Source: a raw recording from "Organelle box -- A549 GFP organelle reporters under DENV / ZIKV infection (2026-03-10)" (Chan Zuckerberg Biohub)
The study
Live A549 human lung adenocarcinoma cells, each well carrying one GFP-tagged organelle marker, were imaged in 3D every 6 h on a spinning-disk confocal with Dengue virus, with Zika virus, or uninfected (two wells). The collection pairs organelle reporters with label-free phase across these conditions.

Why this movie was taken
It is one of 16 Dengue fields with this marker, not chosen for what it shows; Zika and uninfected fields serve for comparison. Left: GFP-tagged H2BC21, a chromatin marker, as a maximum projection that may not span the cells' whole depth (gamma 0.7, fixed contrast; the brightest parts can saturate). Right: label-free phase of the same field, one plane, reconstructed from brightfield. Scale 0.353 µm per pixel. Four frames, at 0, 6, 12 and 18 h after the first; filming began a few hours after virus was added, dose not given. No channel reports which cells are infected. Cells can move, divide or detach unseen between frames. No correction for bleaching, drift or focus. Fields of one well may overlap and are not independent replicates.

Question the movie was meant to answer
Do the number, shape, brightness and chromatin texture of the nuclei, and the look of the cells in phase, change over 18 h in a Dengue-exposed well, and does any change differ from uninfected wells?

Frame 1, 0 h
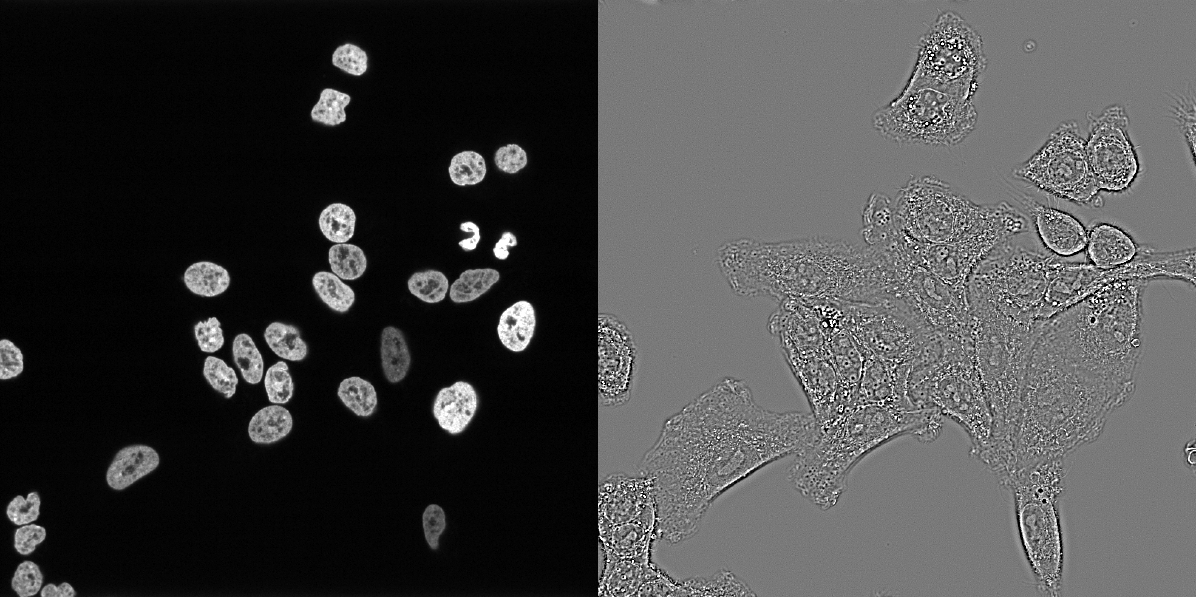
These A549 lung carcinoma cells carry GFP on histone H2B, which is built into nucleosomes, so the signal maps chromatin: brighter where DNA is dense, dark where nucleoli exclude it. Phase shows the cell bodies around those nuclei. Dengue, an RNA virus, is known from other work to replicate on ER-derived membranes in the cytoplasm, although its capsid and NS5 proteins can enter the nucleus and capsid can bind histones. Any chromatin change could therefore be direct, or follow from stress, cell-cycle arrest or death.

For now the population looks attached and cycling. Most of the nearly thirty nuclei are in interphase, with smooth oval outlines, fine reticulated chromatin and clear nucleolar gaps, and many cells lie spread in a cohesive island with thin ruffled margins. Two neighbouring smooth, rounded cells each hold a compact, very bright chromatin mass, one C-shaped; as a matched pair, they are most likely daughters finishing mitosis rather than dying cells. A few nuclei are already lobed or indented, which is common in this cancer line. Nuclear brightness varies widely, probably through unequal reporter expression, with DNA content contributing. Granules crowd the nuclei of an isolated pair, perhaps vesicles or lipid droplets. None of this identifies infected cells; it sets the baseline.

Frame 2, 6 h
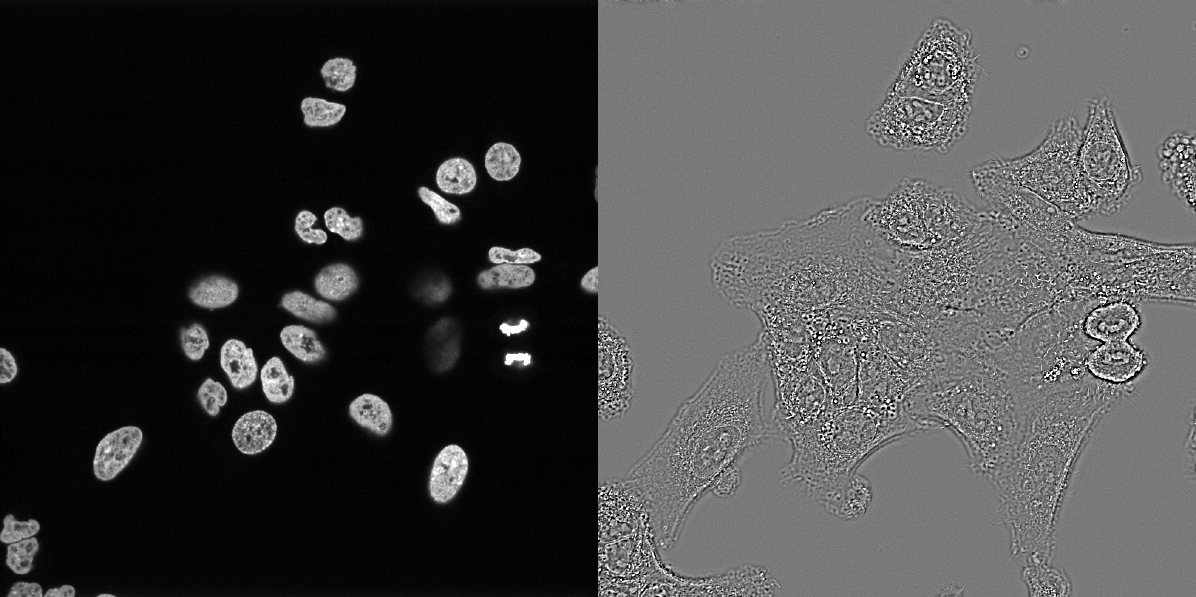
The population is still dividing: a cell at the edge of the island is now in late anaphase or telophase, with two compact, parallel chromosome masses in paired rounded cell bodies that phase shows pinched apart. Its parent was probably the large, bright nucleus seen there at 0 h, whose strong H2B signal would fit replicated DNA, though high reporter expression could do the same. Another cell may be about to follow. At the island's lower margin, a still-spread cell's nucleus has turned coarsely speckled throughout, with a beaded rim, and its nucleoli have become indistinct in phase, so it is probably entering prophase.

The earlier rounded pair is gone, and smooth, elongated interphase nuclei lie nearby in flattened cells. They are probably those daughters, which favours completed mitosis over death. A further division probably went unseen: near the island's top, one round nucleus has been replaced by two smaller, indented ones facing each other, each with roughly half its total H2B signal.

Several central nuclei have lost their nucleolar gaps and sharp rims together, and two are very faint, one of them already dim at 0 h. They have most likely shifted out of the imaged depth, so this is not evidence of chromatin dispersal. A cell cut by the field edge has a blebbed, granular margin and may be stressed, but nothing here points specifically to Dengue.

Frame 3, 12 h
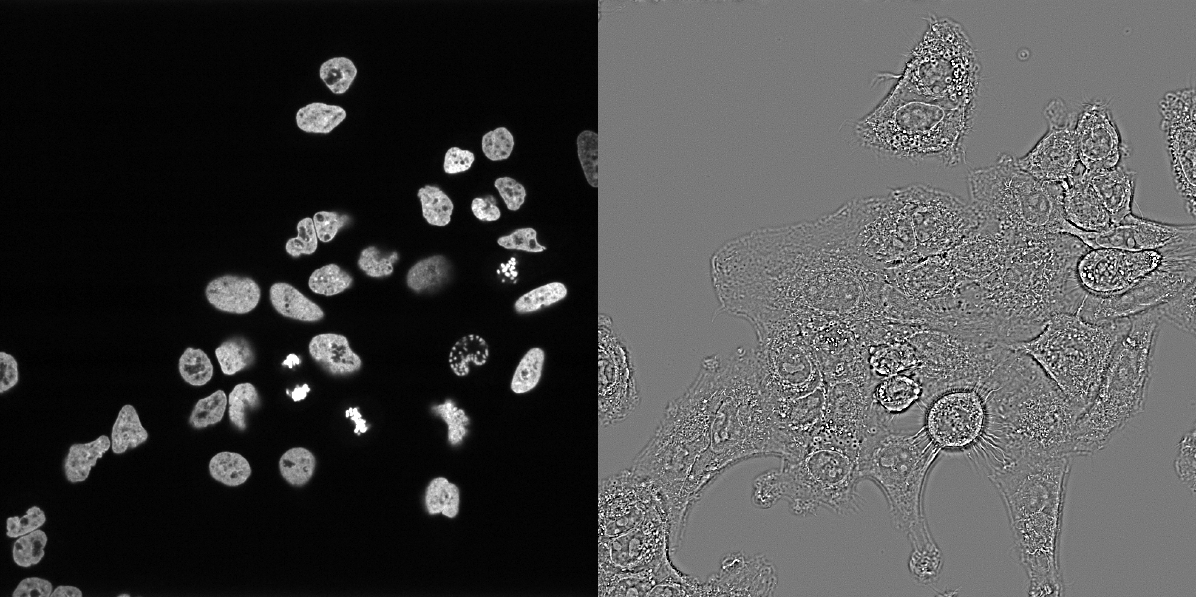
Division has become more prominent, with several cells caught at different mitotic stages. One has rounded up on retraction fibres, its chromosomes gathered in a knobbly plate, so it is probably in late prometaphase or metaphase. Nearby, two small rounded cells with compact chromatin are most likely telophase daughters, though their granular look leaves death possible. A smooth-edged cell holds separate bright clumps without obvious blebs, favouring prometaphase over nuclear fragmentation.

A horseshoe-shaped nucleus in a still-spread cell carries beads of chromatin along its rim. It lies where the faint nucleus was, so it probably belongs to the same weakly expressing cell. These are most likely prophase chromosomes lying against the envelope: a cell in an uninfected well shows the same beaded rim and is replaced by two ordinary nuclei 6 h later. Early apoptotic condensation can look similar, but the cell has not shrunk or blebbed.

Other divisions probably finished unseen. The speckled nucleus at the island's lower margin has given way to two smooth nuclei there, which supports prophase at 6 h. The large nucleus on the left has given way to two smaller ones, and a bright oval nucleus at lower right to two lobed ones; in both cases the pair's total H2B signal roughly matches that of the single nucleus. The upper-right group has more, smaller cells, and smooth nuclei near the earlier anaphase fit its daughters. One faint nucleus has brightened, supporting the focus explanation. The population is still growing; Dengue-driven arrest is not evident, and these frames alone cannot exclude mitotic delay.

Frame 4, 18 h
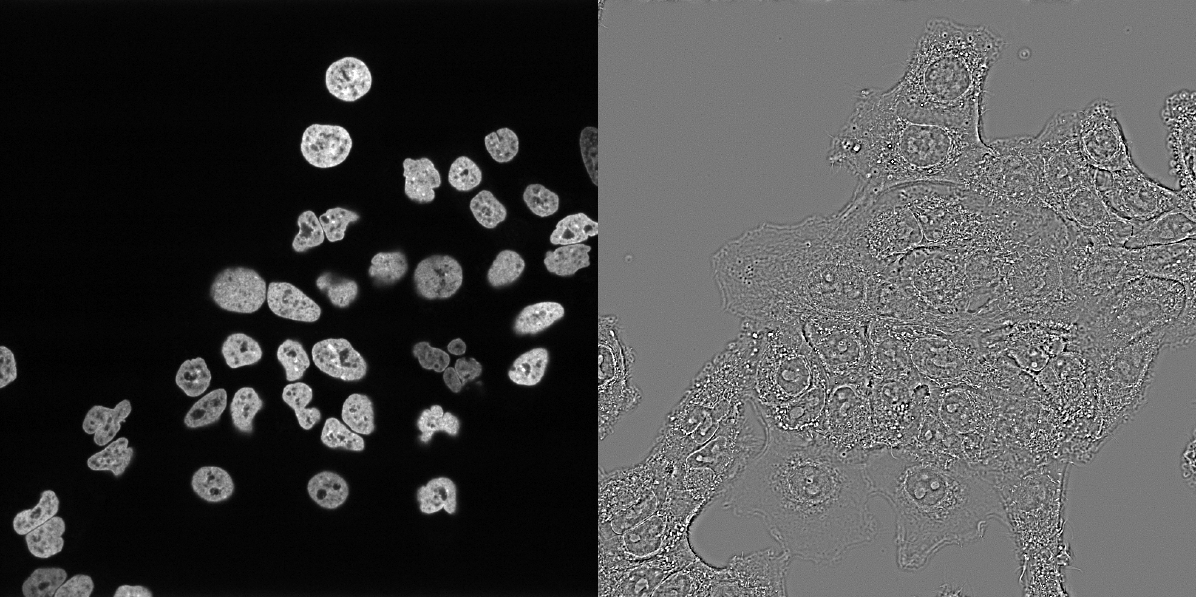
The divisions caught at 12 h have mostly resolved into interphase, and no condensed mitotic figures remain in view. Where the plate-bearing round cell stood, two adjacent nuclei now have decondensed chromatin and nucleolar gaps. The compact telophase pair has likewise given way to two interphase nuclei, one strongly constricted, so death is now unlikely there. The clumped-chromosome cell probably divided too, but its daughters cannot be assigned with confidence. The two cells below the island have spread into thin, broad lamellae.

One outcome is abnormal: the beaded horseshoe has been replaced by a cluster of dim, smooth-rimmed nuclear bodies of unequal size. The dimness fits the weak reporter expression of that cell rather than chromatin loss. Open chromatin and nucleolar gaps argue against apoptotic fragments and suggest chromosome missegregation or mitotic slippage, with envelopes re-forming around separate chromosome groups. Phase shows a dark border between the largest body and the rest, so two abnormal daughters are possible. Uninfected wells also hold nuclei with clusters of small satellite bodies, so Dengue cannot be blamed.

The upper pair's nuclei are larger, rounder and brighter, about 1.5 times their 12 h area, in flatter cells now touching the island. Most other nuclei did not brighten, so S/G2 growth is possible, alongside spreading and better focus. There is no population-wide chromatin collapse or cell loss, and nuclear number rises by a similar proportion in uninfected fields.

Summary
A549 cells carry GFP on histone H2BC21, so the signal follows chromatin as it condenses, segregates and decondenses while the cells spread and divide as an epithelial island. At 0 h most nuclei were in interphase, with clear nucleolar gaps, and one rounded pair was probably finishing mitosis. By 6 h a cell at the island's edge was in late anaphase or telophase, a speckled nucleus at the lower margin was probably entering prophase, and smooth nuclei at 12 h fit the daughters of both. At 12 h several cells were condensed at once, including a rounded cell with a chromosome plate and a compact telophase pair. By 18 h both had given way to interphase nuclei and no mitotic figures remained. The beaded horseshoe nucleus of 12 h was replaced by a cluster of unequal nuclear bodies, probably after faulty segregation or mitotic exit without division. Nuclei rose from 29 to about 41, mainly through division with some entry at the edges, and the island became more crowded.

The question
The movie answers this partly. Nuclear number changes little by 6 h, then rises. Condensed chromatin at 0, 6 and 12 h is largely explained by mitosis, because compact pairs are followed by interphase nuclei. Most nuclei keep ordinary texture, and median nuclear area stays near 160 µm². Lobed nuclei are present from 0 h, and the multi-bodied nucleus appears only at 18 h. Brightness changes are confounded by focus, expression and saturation. In phase, cells spread and pack more closely, without widespread rounding or detachment.

Three uninfected fields from two wells show no clear difference. Their nuclei increase 1.45- to 1.75-fold against about 1.4-fold here, chromatin texture overlaps, and they too contain mitotic figures, a beaded prophase-like nucleus and nuclei with satellite bodies. Median nuclear area falls somewhat in these controls but not here or in a second field of this well; focus, crowding and few fields prevent attributing that to virus. The dose is unknown and infected cells are unmarked, so a small or late effect cannot be excluded. In other work, A549 cells that were all infected looked like mock cells at 28 h, although many cell-cycle proteins had already fallen [PMC3966871].

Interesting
First, the beaded horseshoe (12 h) and nuclear cluster (18 h) could mean chromosome missegregation, mitotic slippage or defective envelope reassembly. Both are dim, like the weakly expressing nucleus there at 0 h, which strengthens the link; confidence in it is moderate, in the mechanism low. Similar satellite bodies in uninfected wells show that virus is not required. Filming every few minutes with a lamin marker, then staining for Dengue antigen and DNA damage, would separate these and show any association with infection.

Second, two neighbouring lobed nuclei on the island's lower right at 12 and 18 h may be daughters of the bright oval nucleus there at 6 h; their combined H2B signal is close to its total. Persistent lobing could reflect inherited segregation errors or squeezing by neighbours. Confidence in the lineage is moderate, as the division was unseen, and in the cause low. Lineage tracking with lamin and centromere markers would test it.

Third, the isolated upper pair's nuclei became rounder and about 1.5 times larger in area between 12 and 18 h as their granular cells flattened and met the island. Their projected H2B signal roughly doubled in one and rose about 1.7-fold in the other, while the typical nucleus did not brighten. Growth in S/G2 is plausible, but flattening or better focus could contribute. Nuclear volume from full z-stacks plus a FUCCI cell-cycle reporter would distinguish them; a lipid dye would identify the granules.

